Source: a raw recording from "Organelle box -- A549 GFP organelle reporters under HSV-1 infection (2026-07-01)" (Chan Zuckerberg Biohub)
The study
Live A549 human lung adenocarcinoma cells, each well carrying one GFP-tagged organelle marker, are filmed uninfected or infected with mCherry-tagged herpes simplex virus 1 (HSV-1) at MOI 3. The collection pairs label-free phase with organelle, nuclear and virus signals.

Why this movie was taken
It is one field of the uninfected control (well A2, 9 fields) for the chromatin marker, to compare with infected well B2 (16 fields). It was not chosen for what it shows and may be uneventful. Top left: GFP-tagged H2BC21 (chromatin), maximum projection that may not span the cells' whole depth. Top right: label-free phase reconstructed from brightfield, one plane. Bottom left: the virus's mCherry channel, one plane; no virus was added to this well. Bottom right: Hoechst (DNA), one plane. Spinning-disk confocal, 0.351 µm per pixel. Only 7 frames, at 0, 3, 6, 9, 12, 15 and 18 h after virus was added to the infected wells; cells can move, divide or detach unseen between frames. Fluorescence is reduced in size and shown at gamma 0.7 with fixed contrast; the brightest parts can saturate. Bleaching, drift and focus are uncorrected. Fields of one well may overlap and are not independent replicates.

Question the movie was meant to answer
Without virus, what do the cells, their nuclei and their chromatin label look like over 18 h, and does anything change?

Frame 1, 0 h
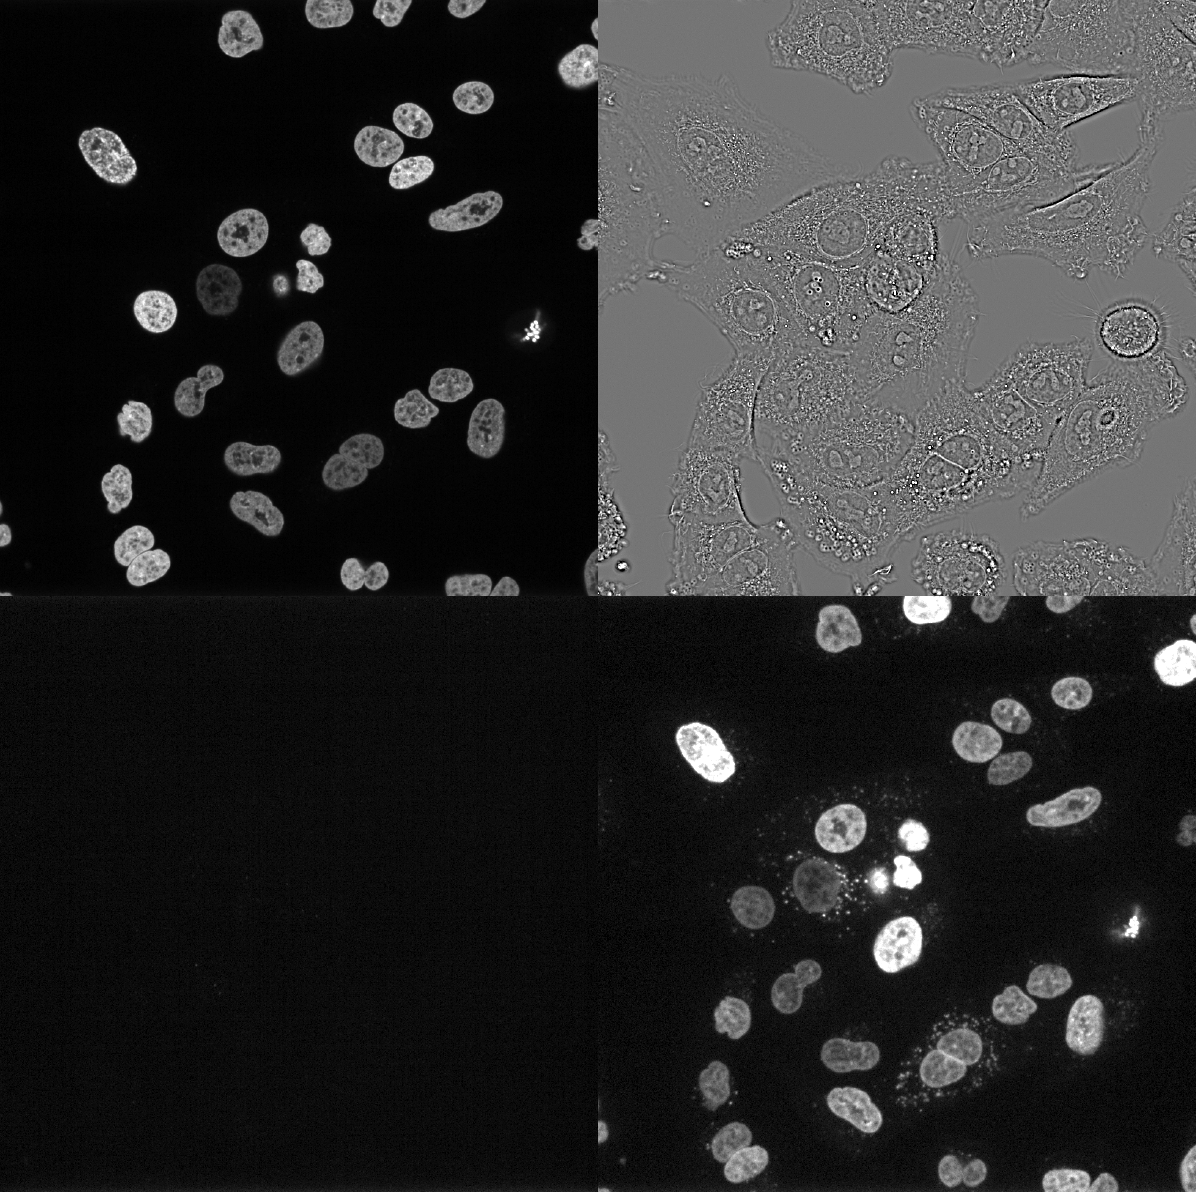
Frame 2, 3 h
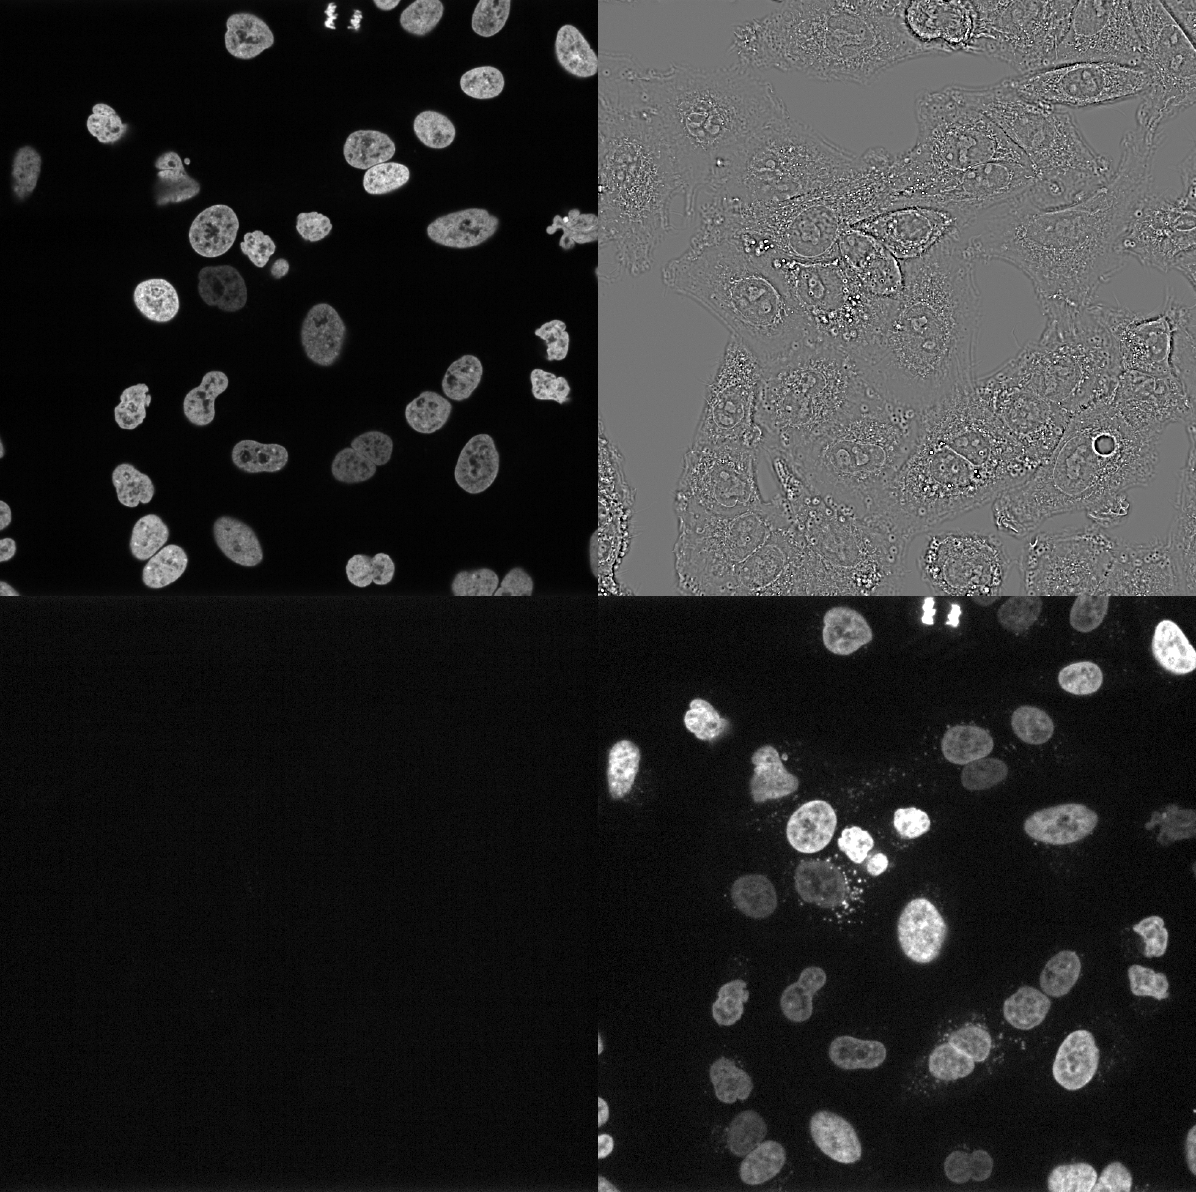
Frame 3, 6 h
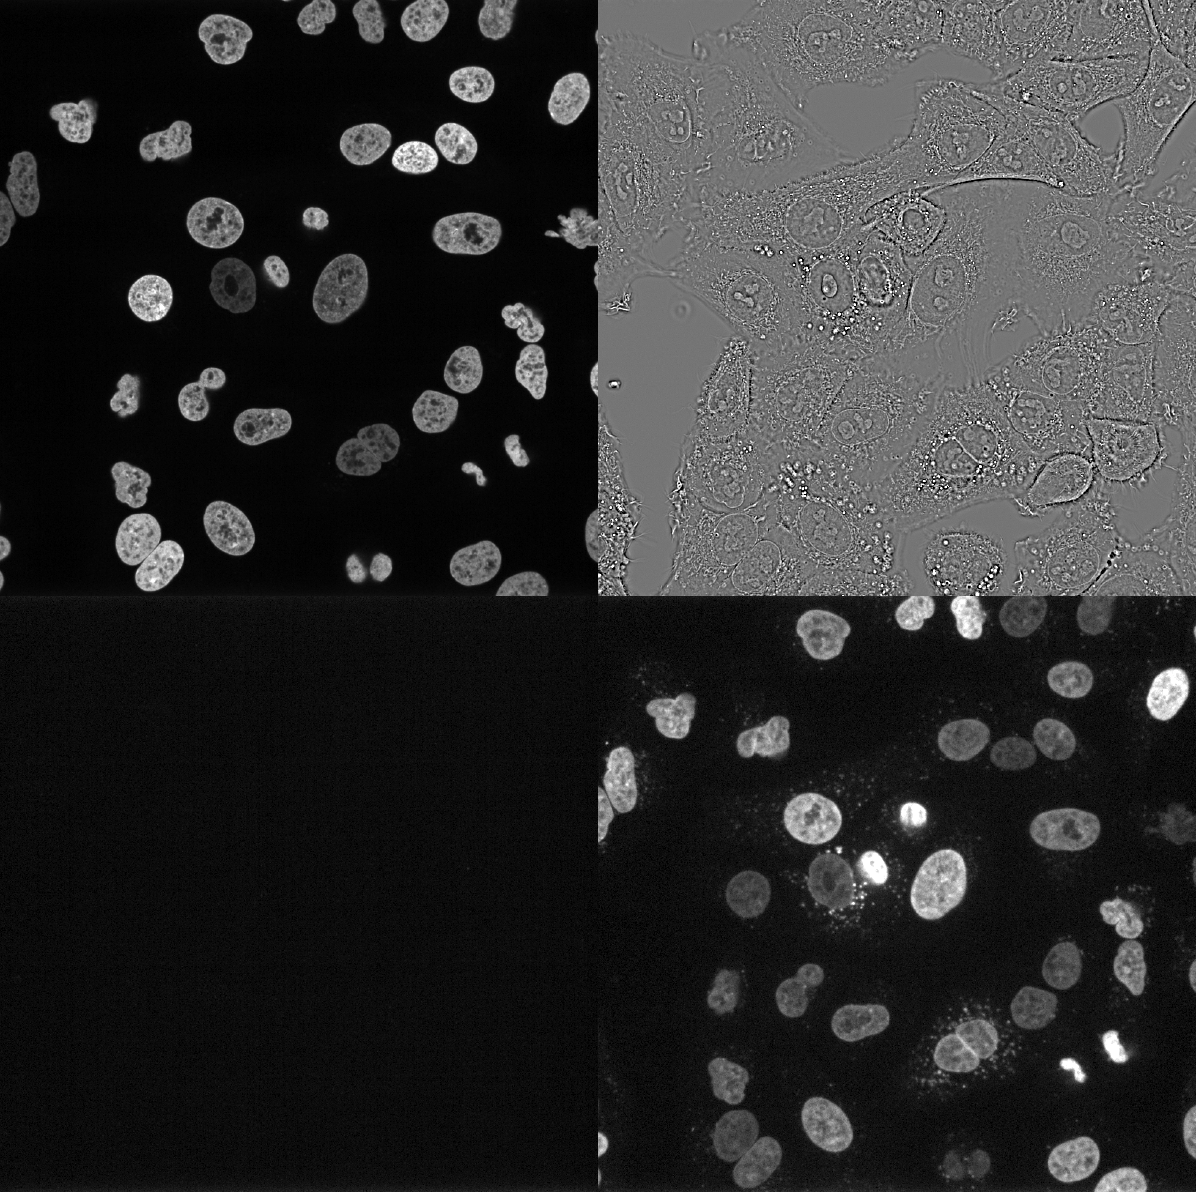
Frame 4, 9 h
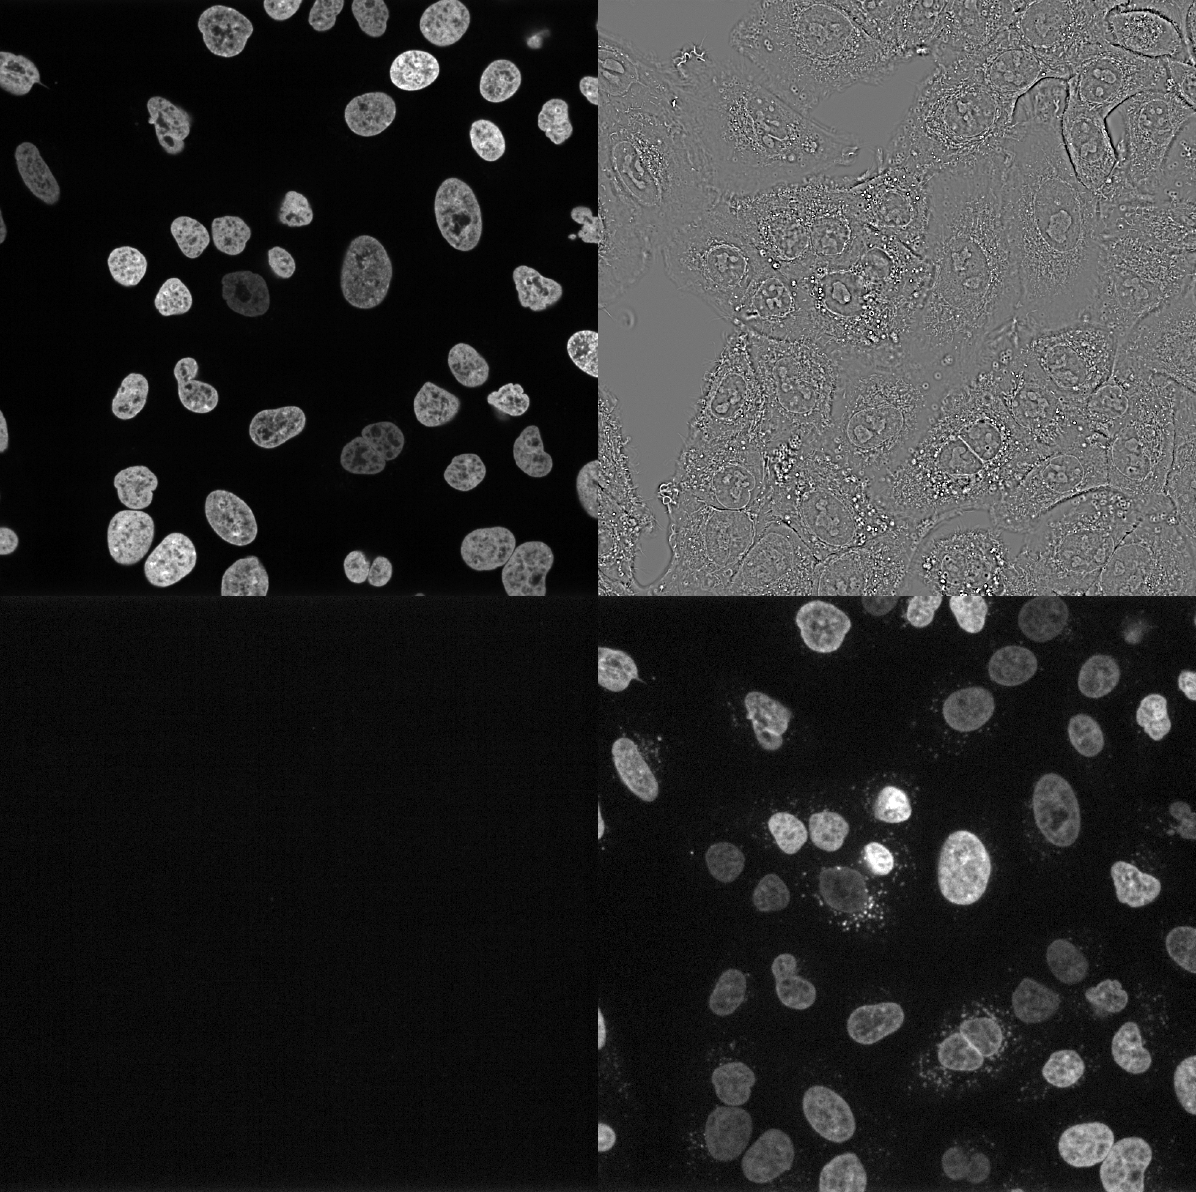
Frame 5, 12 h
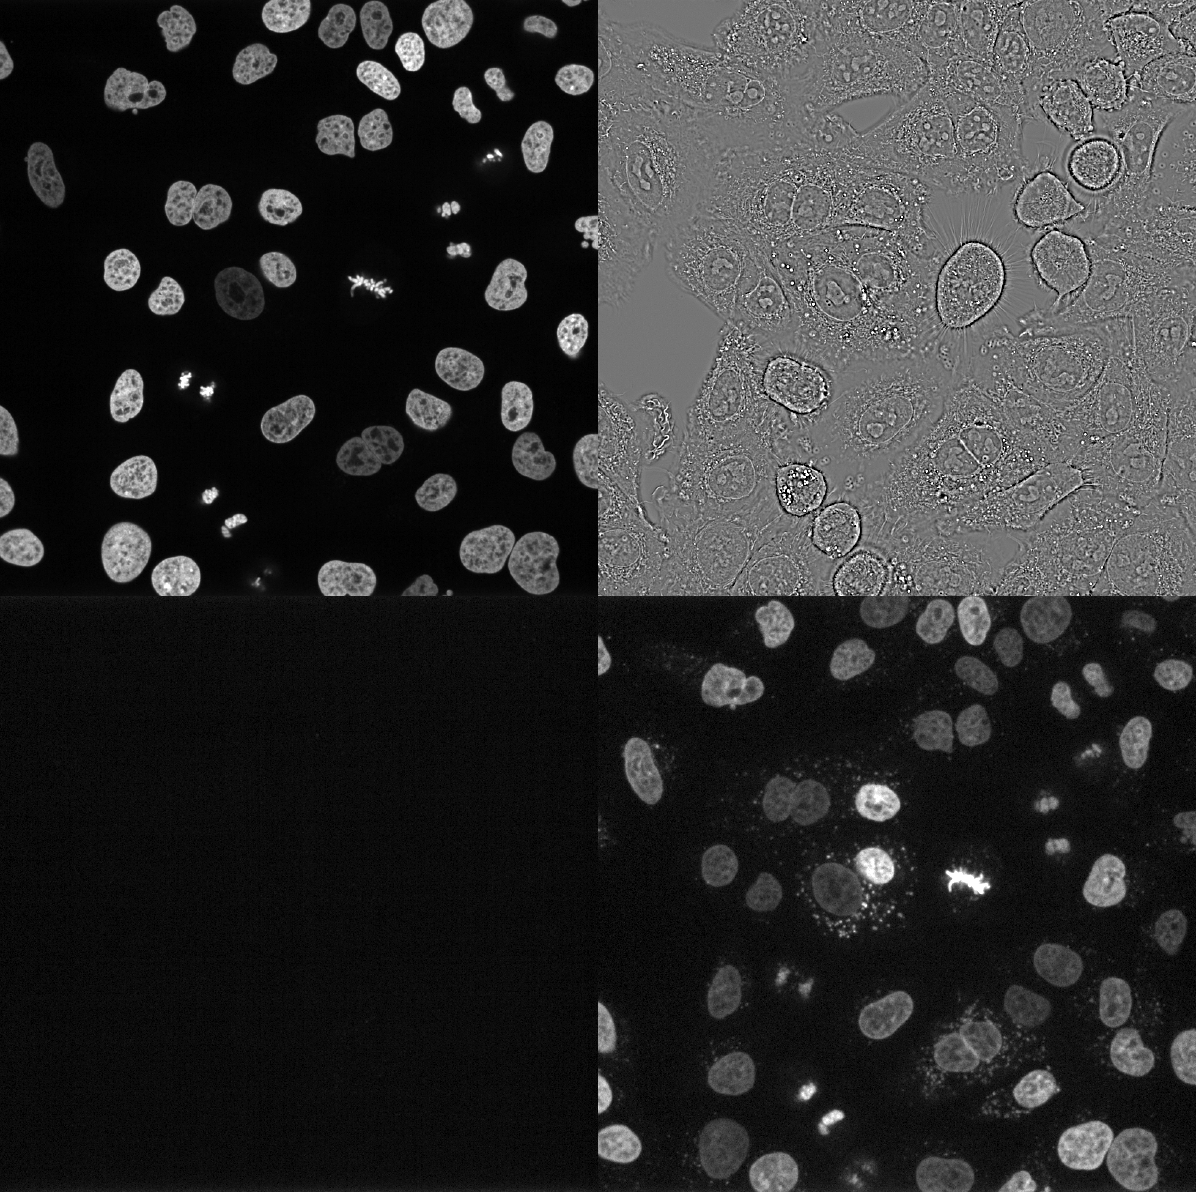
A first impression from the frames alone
Small bright nuclei next to one dot-rich cell drop out one by one: possible cell-in-cell event. Seen: three small, compact, Hoechst-bright nuclei lie against the dot-rich dim nucleus at 0-3 h. Two remain at 6-12 h. At 15 h one of these is only a haze in both labels, while the other touches the dim nucleus inside the same field of dots until 18 h. Phase shows a compact ringed body at about this place at 15-18 h. The touching nuclei keep very different Hoechst levels. Known: in entosis, epithelial tumour cells enter a neighbour, sit in a vacuole, and can live, divide, escape or be digested by lysosomes. Inference: the dot-rich cell may hold or be engulfing smaller neighbours, which would link the compact nuclei, the dots and the haze. Against this, small nuclei enlarged and regained nucleolar holes, and piled-up neighbours would look similar in one plane.

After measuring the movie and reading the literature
Small bright nuclei look like neighbours, not swallowed cells
In one group of uninfected lung cancer cells, three small bright nuclear bodies next to a granule-rich cell appear to belong to two compact neighbours, one of which settles and enlarges beside it while the other's nucleus drops out of view, and nothing seen shows that either was swallowed.

Direct tests of enclosure need a membrane label, a z-stack or close-spaced frames. None is available, so this judgement rests on one cluster in one movie.

When one carcinoma cell enters another, published time-lapse describes a space around the inner cell, a host nucleus bent into a crescent, and an inner nucleus that shrinks and condenses. Inner cells can also survive and leave.

The first reader's sequence is visible: three small Hoechst-bright bodies at 0-3 h, two at 6-12 h, then one plus a haze. In phase, two of the three share one cell outline at 0 and 3 h, so two compact cells are the likelier count. Whether the small sphere was a lobe, or a micronucleus later lost or hidden, is not decided. In a projection a tilted nucleus would also look smaller.

The surviving nucleus comes to within 1.4-5 µm of the H2B-dim nucleus. It shrinks to about 104 µm² at 6-9 h, then enlarges to 197 µm² by 18 h. Regrowth is the reverse of digestion and fits a rounded cell flattening; the brief shrinkage and a tight dark-edged oval at 6 h are what a short-lived enclosure might also give. The dim nucleus stays convex in 7 of 7 frames, and no continuous dark rim forms around the survivor.

The haze nucleus is a separate matter. At 12 h it lies 24 µm away in another cell, across a sharp border. Its H2B sum then falls by about 96 %, leaving a blur even in the projection. It rose out of depth, was extruded or died.

The cytoplasmic dots precede contact, change little in number and sit on granular phase texture. No lysosome marker was used. One of three other uninfected fields ends with a similar layout; none of the three shows the small-nuclei cluster.

Two results go against separate neighbours. No border is seen between the touching nuclei after 12 h; but other close pairs with unequal labels also sometimes lack one. And the dim nucleus's Hoechst rises 1.52-fold from 12 to 18 h while the median tracked nucleus falls to 0.83; it is the highest of the nine dim nuclei with steady area. The rise only returns it to its 0 h level, and its H2B does not rise. Fusion, glow from the bright neighbour, or focus could each explain this.

Conclusion: a neighbour settling beside a granule-rich cell is likeliest, about 70 %; overlap in depth and fusion remain open; cell-in-cell is not supported. The full GFP and phase stacks, which the record says exist, would be the next test.

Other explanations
1. Live cell-in-cell around 6 h with later release, about 5 %. For: tight oval, transient nuclear shrinkage at 6-9 h. Against: no vacuole space, no crescent in 7 of 7 frames, later regrowth. No direct test.
2. Fusion, about 12 %. For: no border at 12-18 h; dim-nucleus Hoechst after background subtraction rises 0.065 to 0.099 (1.52-fold) at 12-18 h while the median of 32 tracked nuclei is 0.83. It is 3rd of 14 Hoechst-dim tracked nuclei, and the highest of the 9 whose area stayed within 0.75-1.4. This went against my reading. Against: the 18 h value only returns to the 0 h value (0.101; 0.117 and 0.125 at 3 and 6 h), before contact; dim H2B does not rise (0.067, 0.066, 0.064). How fast H2B-GFP or Hoechst would equalise after fusion was not tested. Single-plane focus or glow from the bright neighbour could also produce the rise.
3. Two cells overlapping in depth, about 13 % as a distinct case; it also explains the missing border.
4. Haze nucleus digested by the dot-rich cell, below 3 %: it is across a border in another cell.
5. Haze nucleus lifted, extruded or dead: cannot be separated at 3 h spacing.
6. Small sphere a micronucleus lost or hidden, rather than a lobe: open.

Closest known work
Nearest opened: PMC5624876 (passages), entosis in adherent A431 and MCF7: 1.5-2 % of cells; rounded inner cell in a large vacuole, crescent outer nucleus, later shrinkage and chromatin condensation; of 13 followed, 9 degraded and 4 left. Same: adherent carcinoma cells, hour-scale filming, close pairs. Differs: no vacuole or crescent here, and the nucleus regrows.
PMC7563411 (passages opened): review with the same criteria; inner cells may survive and escape.
PMC11468280 (passages opened): long Hoechst live imaging; notes that layered nuclei fall in different focal planes, a limit here too.
PMC2247179 (abstract only): Hoechst 33342 uptake as a drug-resistance readout in human lung cancer; background for unequal staining.
The search 'A549 entosis' showed no A549 time-lapse. Nothing is left as new.

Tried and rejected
Dark-rim score: finds rounded and mitotic cells; no proven cell-in-cell as positive control. Infected B_2_11 enclosed-looking mCherry cell viewed as a possible one; reads as a bright cell among neighbours, not proven. Hoechst transfer test: a check missed the dim nucleus because it moved too far, so it was rerun with looser tracking; the result leans towards fusion but the automatic tracks include mismatches (the two larger rises have area ratios 0.55 and 0.58). Phase border between close pairs: some lack a visible border, so absence is not diagnostic. Area growth control: n = 16 automatic tracks. Drift of 3-8 px per step: too small to matter. Haze detector: clear event here, a small one near the top edge at 18 h, small hits mostly at edges in controls.
Projection and excerpting: GFP is a maximum projection, so tilt and overlap can change apparent area and hide a body; Hoechst and phase are single planes; 3 h gaps leave identities at 3-6 h inferred. These could produce the 3-to-2 step and the haze.

